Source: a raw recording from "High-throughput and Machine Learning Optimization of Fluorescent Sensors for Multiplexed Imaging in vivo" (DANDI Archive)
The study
The project optimizes genetically encoded fluorescent calcium sensors and asks how well they report neuronal activity in vivo. Neurons in the primary visual cortex of living mice express one green (eGCaMP2+ or jGCaMP7s) or red (jRGECO1a or jRCaMP1b) sensor. Several fields and depths per mouse were filmed by two-photon microscopy, during spontaneous activity (green) or drifting gratings (red).

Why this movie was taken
It is one of the spontaneous-activity recordings, with no visual stimulus: mouse EG010 (P90), sensor eGCaMP2+ (green, brighter when calcium rises with firing), site 2, field 2, 140 µm deep; the file label adds day 31, 10X objective, 4X zoom, 120 mW. Left panel: fluorescence in gray. Right panel: the same field as dF/F against each pixel's 25th percentile in this clip, from -6.7% (black) to +94.8% (white), smoothed, dim pixels damped; its fine flickering grain is noise. The clip covers 0 to 59.6 s in 150 frames, 0.4 s apart, each averaging 12 raw frames taken at 30 Hz (raw frames 127-1926 of 9640), so faster changes are blurred. Motion and bleaching were not corrected. Contrast is set for this movie alone; the view may be rotated or mirrored. Scale not recorded. The excerpt was not chosen for its content and may be uneventful.

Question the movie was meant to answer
Does eGCaMP2+ fluorescence change during spontaneous activity in this field and, if so, where, when, how strongly and for how long?

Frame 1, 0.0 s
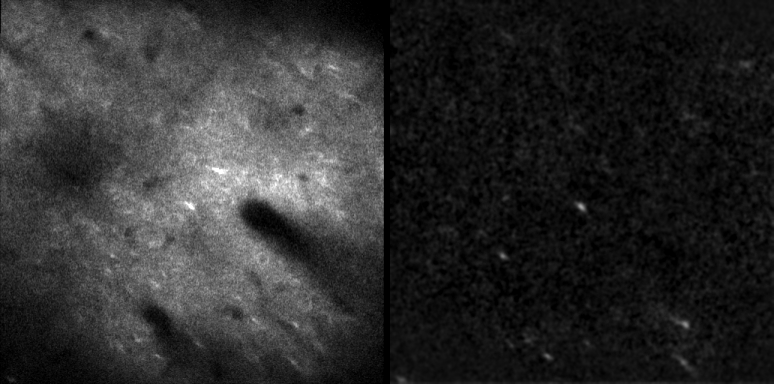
The field is a patch of mouse primary visual cortex, and at 140 µm it probably lies near the layer 1/2 border. Most of the eGCaMP2+ signal comes from neuropil, a dense felt of dendrites and axons too fine to resolve, with short brighter processes running mostly along one oblique direction. Blood carries no sensor, so the thick dark club near the centre and the smaller one below are probably vessels or their shadows; the small dark spots may be capillaries, unlabelled cells or nuclei that exclude sensor.

When a neuron fires, voltage-gated channels admit calcium, which binds the sensor's calmodulin domain and brightens its fluorophore; pumps and buffers then clear the calcium and the signal decays. With no stimulus shown, any transients here reflect ongoing cortical activity, and the experiment asks whether the sensor can report them.

At this moment the network looks largely quiet, with most neuropil close to its baseline. A few small, isolated sites are raised in dF/F, notably a compact one left of the large vessel and short streaks near the lower edge. These are probably local calcium elevations in single neurites or boutons, although one frame cannot exclude small tissue shifts moving bright processes into focus.

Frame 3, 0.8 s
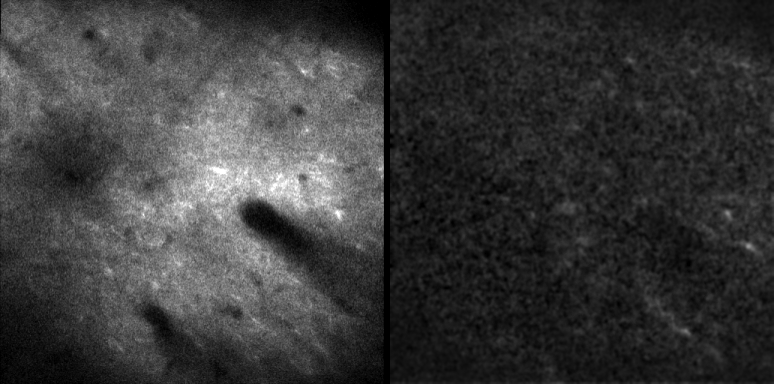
Activity has shifted from a few isolated sites to a faint, shared rise across much of the neuropil. Between 0.4 and 0.8 s the dF/F background lifts modestly, mainly in the upper and right-hand tissue, while the strip along the large vessel, which holds little sensor, stays dark. A rise this diffuse probably sums small calcium increases in many unresolved axons and dendrites that become active together, as cortical populations often do without a stimulus.

The compact site left of the vessel was already weaker at 0.4 s and is indistinguishable from its surroundings by 0.8 s, as expected if its calcium were being cleared. Another process, near the upper right edge, brightens briefly at 0.4 s and then fades. By 0.8 s, new spots and a thin oblique streak appear to the right of the vessel and below it. Because several fine processes vanish as others appear, a small focus shift may explain part of this turnover; it would explain the broad rise less easily.

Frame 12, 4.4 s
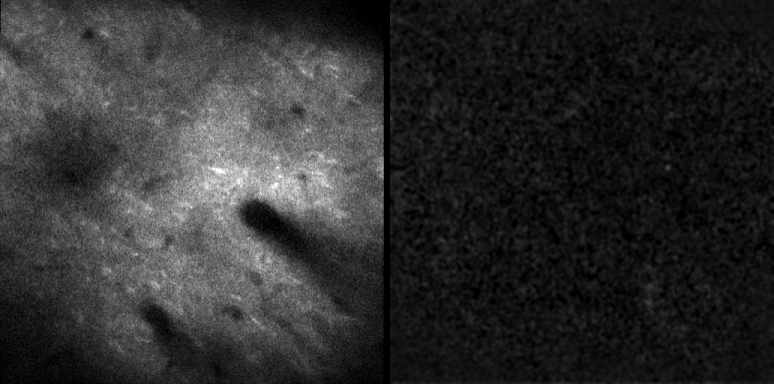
The network passes through a brief burst of activity and then falls quiet. From 1.2 s, and clearly by 1.6 s, several round, cell-sized bodies light up together with the neuropil, which stays about 8% above baseline until 2.0 s. They are probably upper layer 2 somata, and some show a darker core, as expected if the nucleus excludes eGCaMP2+. The strongest reaches the top of the dF/F range.

Participation is staggered: two somata bright at 1.6 s have largely faded by 2.0 s, while others and a branched process above the vessel brighten. That process, probably a dendrite or a small cell with its dendrites, dims by 2.4 s and flares again to the top of the range by 3.2 s. A soma at the upper left behaves the same way, peaking at 2.0 and again at 2.8 s, which suggests a second bout of firing. The vessels stay put, so a focus shift explains this poorly.

By 4.4 s somata and neuropil are near baseline, so calcium clears and the sensor dims within about a second. One of these somata, just left of the vessel, was already faintly raised at 0.8 s. It sits beside the compact site of the first frame rather than on it, so that site is still probably a neurite.

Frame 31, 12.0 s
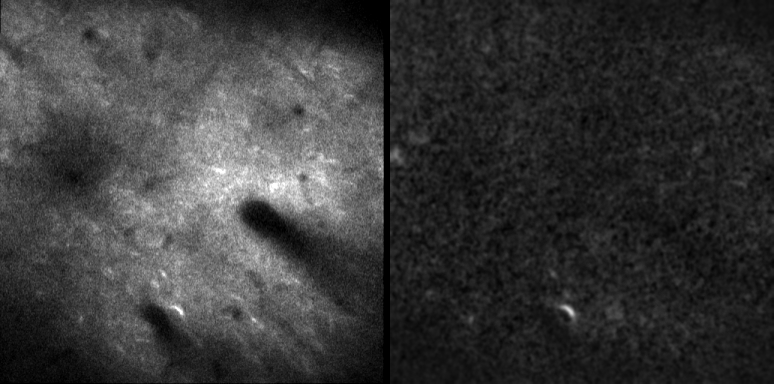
After the burst, the network falls into sparse, unsynchronised activity, led by one strong event in a single neuron. The upper-left soma jumps from baseline to the display ceiling within one frame at 6.0 s, as expected for a burst of spikes, and is still near it at 6.4 s. A thin process running upward from it, probably a dendrite, is bright only in the first of these frames. The soma is moderate at 6.8–7.2 s, faint at 7.6 s, raised again at 8.4 s and gone by 10.0 s. It dims and recovers, so this neuron probably fired again rather than clearing calcium slowly from one burst.

Elsewhere cells and neurites take turns while the neuropil is mostly near baseline. The soma just left of the large vessel brightens at 5.2 s, a compact site near the lower edge reaches the ceiling at 10.0 s, and a short neurite at the right flashes at 10.4 s, as expected if each follows its own inputs.

By 12.0 s the strongest signal is a crescent against the smaller vessel, already faint at 11.6 s. It may be the cytoplasm of a neuron around a dark nucleus, or a process curving along the vessel wall. Vessel movement is less likely, because the larger vessel gains no such rim. The neuropil also rises by about 6%, perhaps another shared bout.

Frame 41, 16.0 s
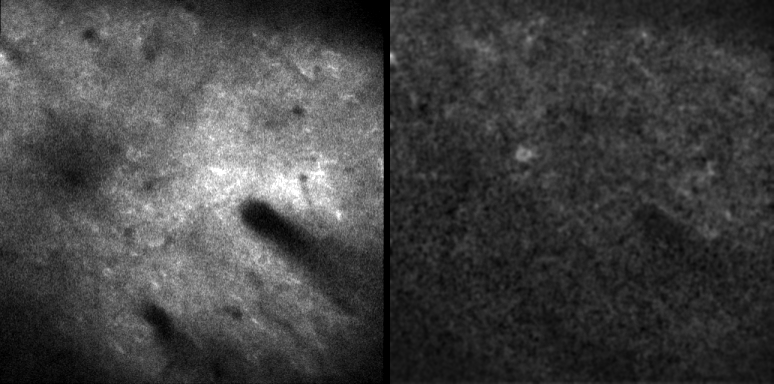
Single neurons fire in turn, the field falls quiet, and then a shared rise begins. At 12.8 s the upper-left soma again jumps to the top of the dF/F range, as at 6.0 s, probably reflecting a burst of spikes. A faint straight process slanting away from it, in the same place as one barely visible at 6.0 s, is probably its dendrite. The process is almost lost by 13.2 s while the soma stays bright, perhaps because thin dendrites, with more membrane per volume, clear calcium faster. The soma is almost at baseline by 14.0 s, when another soma, above the large vessel, is active.

The crescent beside the smaller vessel is gone by 12.8 s while the vessel stays in place, favouring a brief calcium transient. A similar curved process lies next to a dark capillary below the large vessel; it is raised from 13.2 to 14.0 s and then fades.

After near silence at 14.4–15.2 s, the neuropil rises to about 6% at 15.6 s and 12% at 16.0 s. The rise is roughly twice as large in the upper tissue as in the lower, and a ring-shaped soma whose dark core is probably its nucleus joins it. This resembles the start of another population bout.

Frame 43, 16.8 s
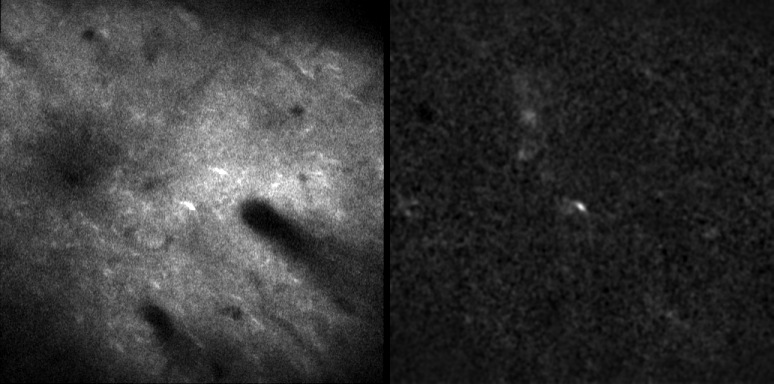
The shared neuropil rise lasts for one more frame, and activity within it concentrates in a local group of cells and processes before the tissue quiets. At 16.4 s the neuropil is still about 10% above baseline, most in the upper tissue, and a compact body just above the earlier ring-shaped soma reaches the top of the dF/F range, with fine processes radiating from it. It is probably a neuron and its proximal dendrites, since astrocyte calcium signals are usually slower. The neuropil is highest in the same part of the field as these cells, which fits shared local activity.

In the same frame, short bright segments appear in a broken line toward the large vessel. They may be one dendrite weaving through the focal plane or neurites of several co-active cells. Most fade by 16.8 s, the body falls to a faint patch and the neuropil to about 4%.

One segment left of the vessel stays bright, so thin processes do not always clear faster than somata. It lies against a soma that is only weakly raised, where the compact site flashed at 0.0 s. It probably received more calcium, through continued firing or a local dendritic event, or belongs to another neuron.

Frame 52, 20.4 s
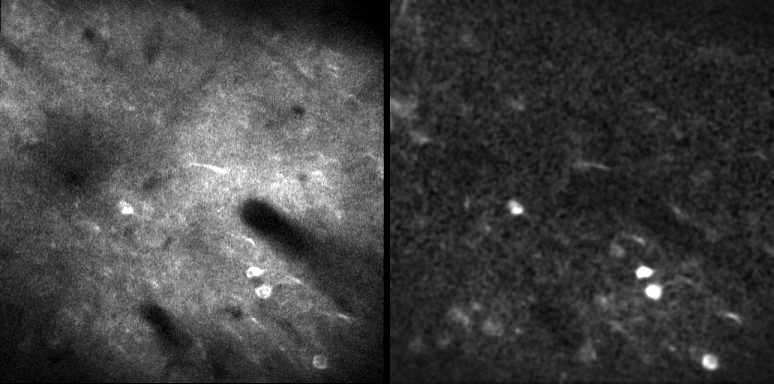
The cortex moves from a small bout through near silence into its strongest population burst so far. At 17.6 s the bright segment left of the vessel has faded as its calcium clears, but a soma above the large vessel, another between the vessels and the neuropil, at about 8%, rise for one frame. At 18.0–18.4 s almost nothing is active except one tiny site, probably a neurite or bouton.

The soma between the vessels leads again from 18.8 s. One at the far left peaks at 19.2 s, and both fade as others join. By 20.0 s the neuropil rises broadly and a cluster below the large vessel lights up. At 20.4 s two adjacent somata there, another left of the vessel and one near the lower edge reach or approach the display ceiling, so their true peaks may exceed 95%. The left soma does this within 0.4 s, as expected for a burst of spikes. Several keep dark cores in the fluorescence, supporting nuclear exclusion of the sensor.

Shared input or recurrent excitation probably recruits these cells. The neuropil now rises most in the lower tissue, where most of them lie, unlike at 16.0 s when the upper tissue led. With the steady vessels and graded rises, this favours firing over a focus shift.

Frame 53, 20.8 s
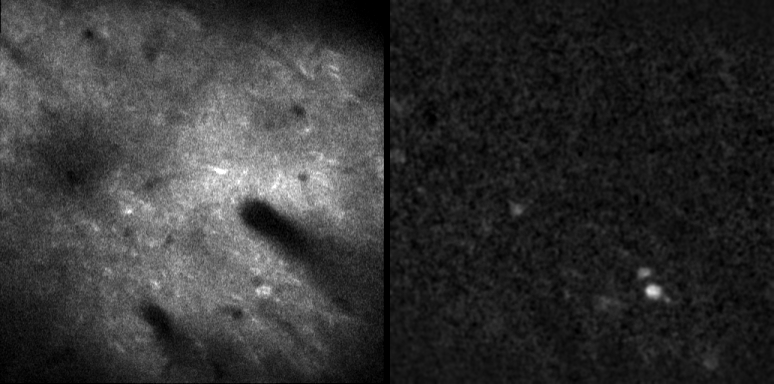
The population burst collapses within 0.4 s as firing apparently stops and calcium is cleared, but cells leave it unevenly. The neuropil falls from about 10% to 3%, most thin neurites return to baseline, and the soma near the lower edge almost disappears. The soma left of the large vessel falls from the display ceiling to a faint patch. Of the two adjacent somata below the vessel, the upper is now weak while the lower stays strongly raised, probably because it took in more calcium or fired for longer.

The neuropil's drop is about as quick as those at 2.4, 16.8 and 18.0 s, so fast clearance is its usual behaviour here. In cultured cells eGCaMP2+ decays about as fast as jGCaMP7f (PMC10441480), so a fall of this speed is plausible for the sensor. The left soma changes from a compact body to a fainter triangular outline, as expected when it drops below the ceiling that hid its shape. The vessels and dark capillaries stay in place and the resting processes keep their contrast, so nothing points to a different focal depth, although a very small one cannot be excluded.

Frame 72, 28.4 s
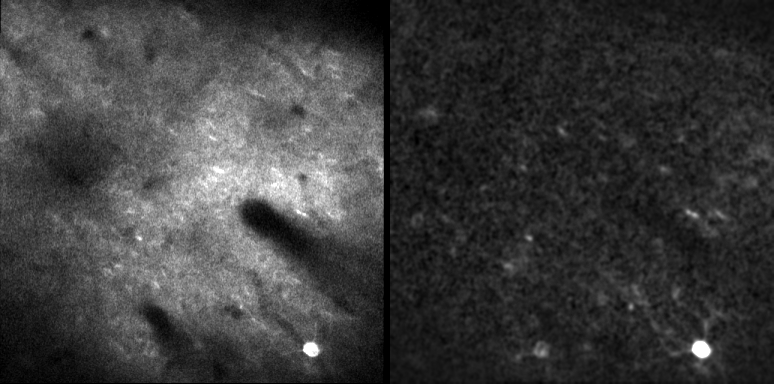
The cortex passes through several short bouts separated by near-silent gaps, and then one neuron produces an exceptionally strong calcium signal. At 21.6 s the upper-left soma reaches the display ceiling, its dendrites visible for that frame, while a soma below the adjacent pair is moderately active. By 22.0 s the lower soma of the pair has cleared its calcium. Somata around the large vessel join at 22.4 s, and all are quiet by 23.2 s.

A second round runs in a different order. The soma below the pair saturates first, at 24.0–24.4 s, and is fading when the upper-left soma reaches the ceiling at 25.2 s together with one just below the large vessel. Because the two neurons exchange the lead and peak about a second apart, their coincidence does not establish a connection.

After silence at 26.0 s and faint activity at 26.8–27.2 s, a soma near the lower edge saturates by 28.4 s and is conspicuous even in raw fluorescence. Fine processes radiating from it are probably its dendrites, raised by back-propagating spikes or synaptic input. The neuropil rises by about 8%, and short neurites flash right of the vessel. The missing dark core may reflect saturation, sensor in the nucleus, or an off-centre section.

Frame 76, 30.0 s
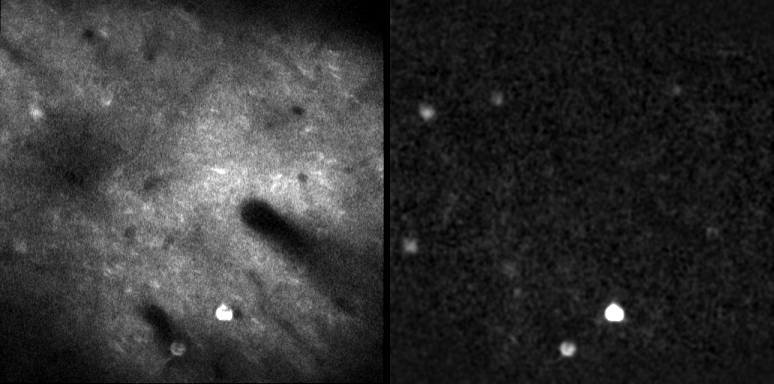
The cortex enters a run of strong, staggered firing in which individual somata peak one after another over a raised neuropil. The neuropil stays about 7–8% above baseline from 28.4 to 29.6 s and falls to 2% at 30.0 s, so this is a population bout like the one at 20 s, but drawn out. The neuron near the lower edge stays at the display ceiling at 28.8 s, then clears its calcium by 29.6 s. The upper-left soma saturates from 28.8 to 29.6 s. Others join by 29.2 s, including a triangular soma below the large vessel, probably a pyramidal neuron, which saturates from 29.6 s, when at least three more somata reach the ceiling. By 30.0 s it dominates as most others fade. Shared, temporally spread input may recruit these cells, but chance overlap is possible.

In the lower-edge, upper-left and triangular neurons, radiating dendrites appear in the first ceiling-level frame and are mostly gone 0.4 s later while the soma stays bright. This strengthens the idea of faster dendritic clearance, although saturation hides somatic decline. The lower-edge soma appears mottled as it dims, and a neighbour beside the smaller vessel forms a ring, so saturation probably hid the former's dark nucleus.

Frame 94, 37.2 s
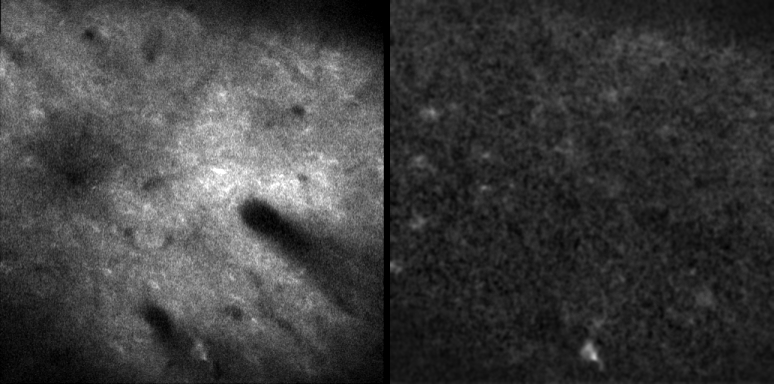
The cortex passes from staggered firing through a second strong bout and near silence into a new diffuse rise, while the upper-left neuron fires repeatedly. From 30.8 s a neuron just left of the large vessel brightens to the display ceiling with several branching dendrites, and the neuropil rises by about 7%. At 32.0 s the upper-left neuron, another above the large vessel and a cell near the smaller vessel join it, three of them at the ceiling. The neuron by the vessel is faint by 32.4 s and near baseline by 33.6 s, as expected once firing stops and calcium is cleared.

The upper-left soma goes from near baseline to saturation at 32.0 s, stays there until 32.8 s, weakens by 33.6 s and saturates again at 34.4 s. Its renewed rise suggests a second burst of spikes rather than one slow decay. In both bouts its dendrites appear in the same places as before, in the first frame only, and then fade while the soma stays bright. A chance focus shift would not repeat this so exactly, so dendritic calcium probably clears faster.

At 36.0 s almost nothing is active; at 37.2 s the neuropil lifts broadly, by about 9%, and a small angular cell near the lower edge brightens.

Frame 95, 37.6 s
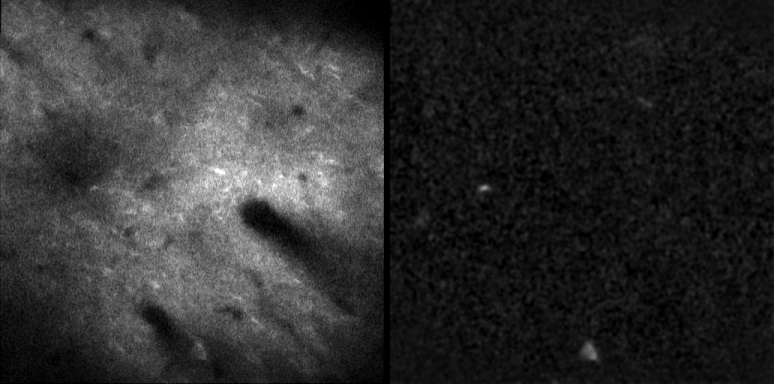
The diffuse neuropil rise ends within 0.4 s, leaving the cortex almost silent apart from a few isolated sites. The neuropil falls from about 9% to under 1% across the whole field. This is among the faster falls so far, but the neuropil dropped almost as steeply at 2.4 and 18.0 s, so a brief episode of activity in many fine axons and dendrites, quickly cleared, can explain it. Because few somata took part, the axons may belong largely to cells outside this plane. Resting processes look sharper after the fall mainly because the haze around them has dimmed; they keep their own brightness. A dark capillary below the large vessel changes outline, as it also does at quiet times, perhaps as blood cells pass. A small depth change cannot be excluded, but nothing here requires one.

The angular cell near the lower edge stays raised but dims, and its bright patch with fine extensions becomes a more even triangle. It is probably a neuron clearing calcium after firing. A compact site well to the left of the large vessel, already faintly raised, brightens against the falling background. It is probably a neurite or bouton gaining calcium.

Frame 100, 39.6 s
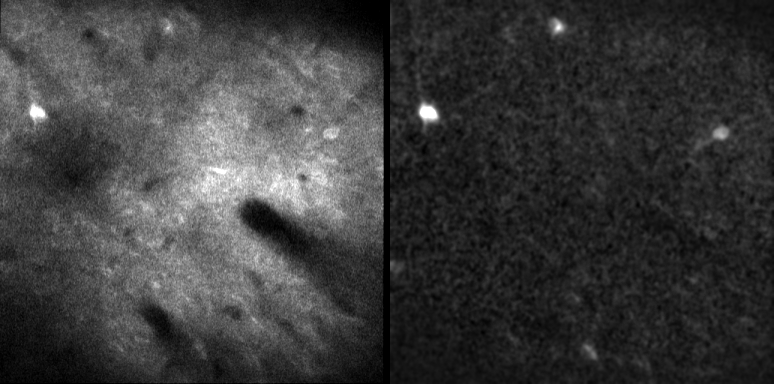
The cortex falls silent for about a second, then a few neurons begin a new, staggered bout of firing. At 38.0–38.8 s almost nothing is active except a faint patch at the upper left at 38.4 s. By 39.2 s that soma and another near the top edge are raised, and by 39.6 s the upper-left one reaches the display ceiling. Its climb over two frames suggests calcium accumulating through a burst of spikes. Thin processes above and below it are probably its dendrites.

A soma at the right joins only at 39.6 s, with a short process and a dark core that supports nuclear exclusion. The neuropil rises over the same two frames, to about 4% and then 7%, so shared input is plausible.

The angular cell's site is weakly raised again at 39.6 s. It and the compact site had both faded almost completely by 38.0 s, as expected for modest calcium loads that clear quickly. The tiny site below the large vessel that was active at 18.4 s flashes again at 39.2 s in the same place, so it is probably a bouton or neurite with its own recurring calcium events.

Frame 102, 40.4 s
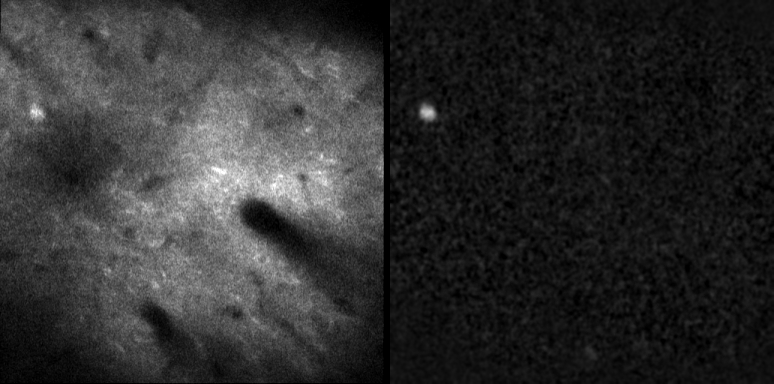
The staggered bout dies out almost as soon as it begins, leaving one neuron still well above baseline. By 40.0 s the top-edge soma has nearly vanished and the right-hand soma is a faint patch without its process, while the angular cell near the lower edge brightens. It is almost gone by 40.4 s. Because this cell rises as the others fall, the neurons probably follow partly separate inputs.

The upper-left soma holds near the display ceiling at 40.0 s, then dims to about 60% by 40.4 s, a rounder, mottled patch. Its dendrites, visible at 39.6 s, are already gone at 40.0 s. The soma's slower fall probably reflects a larger calcium load or firing that outlasted its neighbours'; saturation hides when it began.

The neuropil also drops, from about 7% to 1% by 40.0 s, ahead of the upper-left soma. It sums many small processes, so it should clear faster than one heavily loaded cell body.

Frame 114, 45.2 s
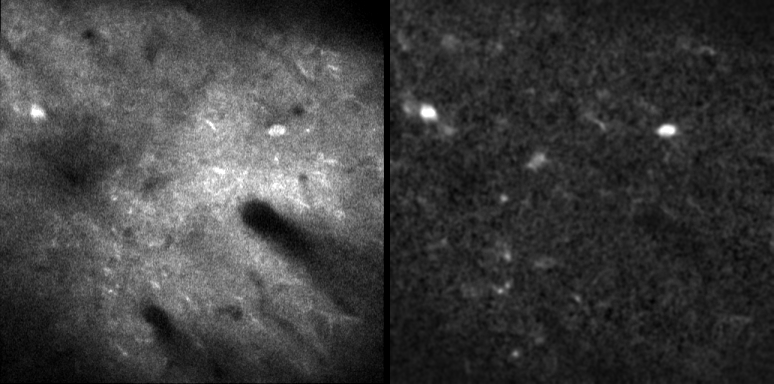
The cortex alternates brief bouts of firing with near silence, then starts a new shared bout. The upper-left soma clears its remaining calcium by 41.2 s, in keeping with the roughly one-second return to baseline seen earlier. At 42.0 s a different neuron near the top edge lights up, with a darker core and a faint process. A short bright neurite beside the smaller vessel flashes with it, at the site that was bright at 10.0 s, and the neuropil rises by about 5%. All are gone by 42.8 s, when only a tiny site, probably a bouton or neurite, remains raised.

After near silence at 43.6–44.4 s, the upper-left soma leads at 44.8 s, jumping to the display ceiling with its dendrites visible in the same places as before. A soma above the large vessel is weak in that frame and reaches the ceiling at 45.2 s, when fainter somata and scattered puncta join. The neuropil climbs over both frames, to about 6% and then 9%. The stepwise recruitment makes shared or recurrent input plausible. The upper-left neuron has now fired in many separate bouts, so it is probably among the field's more excitable or strongly driven cells.

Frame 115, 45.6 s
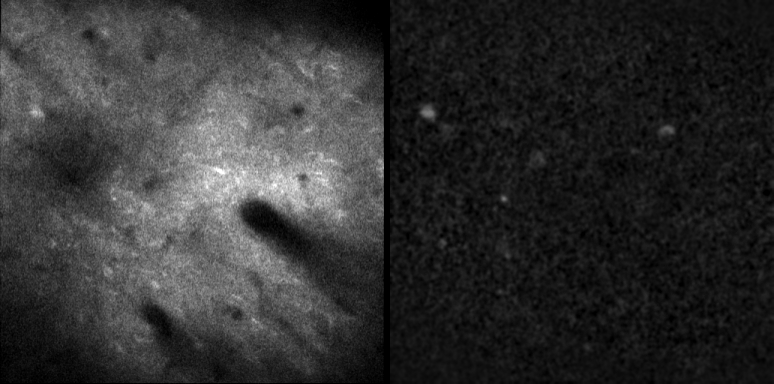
The shared bout collapses within 0.4 s, probably because firing stops and calcium is quickly cleared. The upper-left neuron drops from the display ceiling to a moderate, mottled patch but is still the most active cell, and the soma above the large vessel falls to a faint patch with a brighter upper rim, perhaps cytoplasm around its nucleus. Both keep residual calcium where they fired, which supports real transients, although saturation hides how far they fell.

The neuropil falls from about 9% to 2% and most scattered puncta fade with it. The rise had built over two frames alongside the somata, and its end matches theirs, so it probably reflects shared activity in fine processes. Resting processes and dark capillaries look much the same before and after, so there is no clear sign that the tissue changed depth. A fainter soma left of the large vessel changes from an oblique body to a dim, rounded triangle as it loses calcium. A compact site further left, probably a bouton or neurite, dims less than its surroundings, so its calcium probably remains raised.

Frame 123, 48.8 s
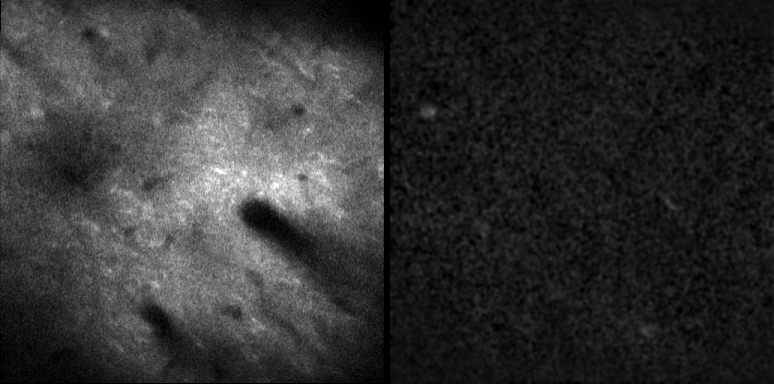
The upper-left neuron fires again, almost alone, in an otherwise quiet cortex. It first clears its calcium from the previous bout: at 46.0 s its soma is a notched ring, probably cytoplasm around a nucleus that excludes the sensor, and by 46.8 s it is at baseline. By 47.2 s it saturates within one frame, as expected for a burst of spikes, while the neuropil stays flat. Two thin processes leaving it, probably dendrites, are raised only then, in the same places as in its earlier bouts, so faster dendritic clearance is the likely reason they vanish.

The soma is still strong at 47.6–48.0 s, moderate at 48.4 s and faint at 48.8 s, so its calcium signal outlasts 1.6 s. A return to baseline within one second therefore does not hold for strong events, though saturation and continued firing obscure the true rate.

A far-left soma joins weakly at 47.2 s, then fades, and another below the large vessel is weakly raised at 48.0 s. Later, short neurites flash near the top edge and beside the large vessel, one frame each.

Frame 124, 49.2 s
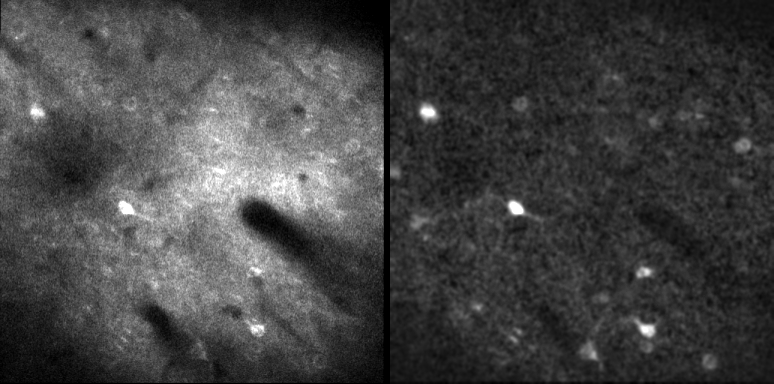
The cortex jumps from near silence into a shared burst: within 0.4 s several neurons across the field gain calcium together. The upper-left neuron, still faintly raised from its last bout, returns to the display ceiling, so it probably fires again before clearing its calcium. The soma left of the large vessel saturates from baseline, with thin processes, probably dendrites, leaving opposite ends. Two somata below the vessel also brighten strongly; the lower one has a stout process and was already faintly raised at 48.8 s. The angular cell near the lower edge joins more weakly.

Several weaker somata, notably at the right and lower right, appear as rings, again fitting nuclear exclusion of the sensor. The neuropil jumps with them to about 12%, matching its largest rise so far, and does so in every part of the field. Shared or recurrent input probably recruits these cells. The resting texture looks smoother because this added haze lowers its relative contrast. The resting processes keep their own brightness, so a focus shift is not needed to explain the rings.

